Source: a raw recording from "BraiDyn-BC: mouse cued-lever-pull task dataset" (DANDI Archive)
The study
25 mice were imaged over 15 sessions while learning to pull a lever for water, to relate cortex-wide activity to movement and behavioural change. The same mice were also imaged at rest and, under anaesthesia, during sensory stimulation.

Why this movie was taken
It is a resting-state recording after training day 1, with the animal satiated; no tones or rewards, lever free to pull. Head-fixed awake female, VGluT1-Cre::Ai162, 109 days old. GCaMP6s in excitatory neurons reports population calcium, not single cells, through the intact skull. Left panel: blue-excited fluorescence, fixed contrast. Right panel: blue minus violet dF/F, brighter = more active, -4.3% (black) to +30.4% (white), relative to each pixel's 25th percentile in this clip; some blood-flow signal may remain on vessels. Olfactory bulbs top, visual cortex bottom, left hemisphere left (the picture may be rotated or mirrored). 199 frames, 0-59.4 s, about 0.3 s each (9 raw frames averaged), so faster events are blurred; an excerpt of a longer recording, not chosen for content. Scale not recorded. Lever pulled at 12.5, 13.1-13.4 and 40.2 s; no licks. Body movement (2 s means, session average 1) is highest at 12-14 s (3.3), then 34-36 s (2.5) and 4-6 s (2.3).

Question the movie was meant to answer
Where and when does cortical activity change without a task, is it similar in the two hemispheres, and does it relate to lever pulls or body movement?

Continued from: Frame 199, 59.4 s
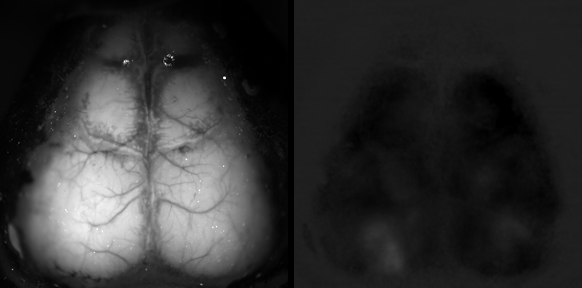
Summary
Excitatory neurons across the dorsal cortex form regional networks linked by callosal fibres and shared thalamic and arousal inputs, and GCaMP6s reports their summed calcium. Here the sheet never settled for long. It alternated between weak, patchy states (0.0, 17.1, 27.6 s) and larger frontal or visual events. In all three highest movement bouts (about 6, 13.5 and 35.4 s), the olfactory bulbs and paired medial patches, probably limb and trunk somatosensory cortex, rose while anterolateral frontal cortex fell. Limb feedback and local inhibition could explain this. Visual cortex swung most widely, with deep troughs at 42.0 and 58.5 s and strong activity at 15.3, 47.4 and 48.9 s. Abrupt bursts recurred from 11.7 s on, some frontal (21.0, 27.0, 52.8 s), others sheet-wide (22.8, 29.7, 32.7, 48.9 s). They spared the bulbs and surface glints, came without image shift, and faded at the quick end of GCaMP6s decay (PMC4177405), so brief synchronous firing is more likely than an optical artefact. Whether all of it is normal is unknown. The clip ended with visual recovery from a wide trough at 59.4 s. Residual blood-volume signal remains possible, most of all in the dips.

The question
Mostly answered for where and when; only partly for why. Cortical activity clearly changes without a task, including with no pull (21.0, 47.4, 52.8 s). The hemispheres are usually mirrored, most closely in bulbs and frontal cortex (correlation about 0.98), less in visual cortex (0.81-0.86), which can split (0.6, 42.9, 59.4 s). Across 2 s bins, movement goes with the bulbs and medial patches (correlation 0.5-0.6), hardly with anterolateral frontal cortex (about 0). The bulb-patch pattern with frontal suppression appeared at 6.0 and 35.4 s without pulls, so it fits body movement better than the lever. Pulls did leave a mark: the left patch exceeded the right from 12.6 s and at 40.5 s, opposite the right forelimb used for the lever, whereas the right led at 35.4 s. At the third pull frontal cortex and patches rose at 39.6 s, before it registered. The largest event, 48.9 s, came when movement was well below average. Three pull times and 2 s movement averages prevent a firm account of cause.

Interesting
First, frontal cortex falls as the medial patches rise during movement bouts, and the patches' left-right balance differs between pulls and other movement. This could mean drive shifts from face and mouth areas to the limbs in use. I am fairly sure of the pattern, but not of the mechanism, and the left bias rests on three pulls. Limb and face video, area mapping by sensory stimulation, and recording or silencing of inhibitory neurons would test it.

Second, the two visual cortices sometimes separate: at 42.9 s the right was active while the left was deeply low. Each may follow its own eye input or thalamic state despite callosal links. I am fairly sure of the mismatch, but unsure of the cause. Eye tracking, recording in darkness and callosal silencing would help.

Third, the brief bursts can hand activity from visual to frontal cortex within 0.6 s (26.4 to 27.0 s), or excite frontal while visual cortex is suppressed (52.8 s). They may be arousal-driven. Some GCaMP6 mouse lines, mostly other crosses, have epileptiform events that are also brief, bilateral and above 10% (PMC5604087); nothing here decides between these. Unaveraged frames, cortical field potentials, pupil tracking and a GFP control mouse would.

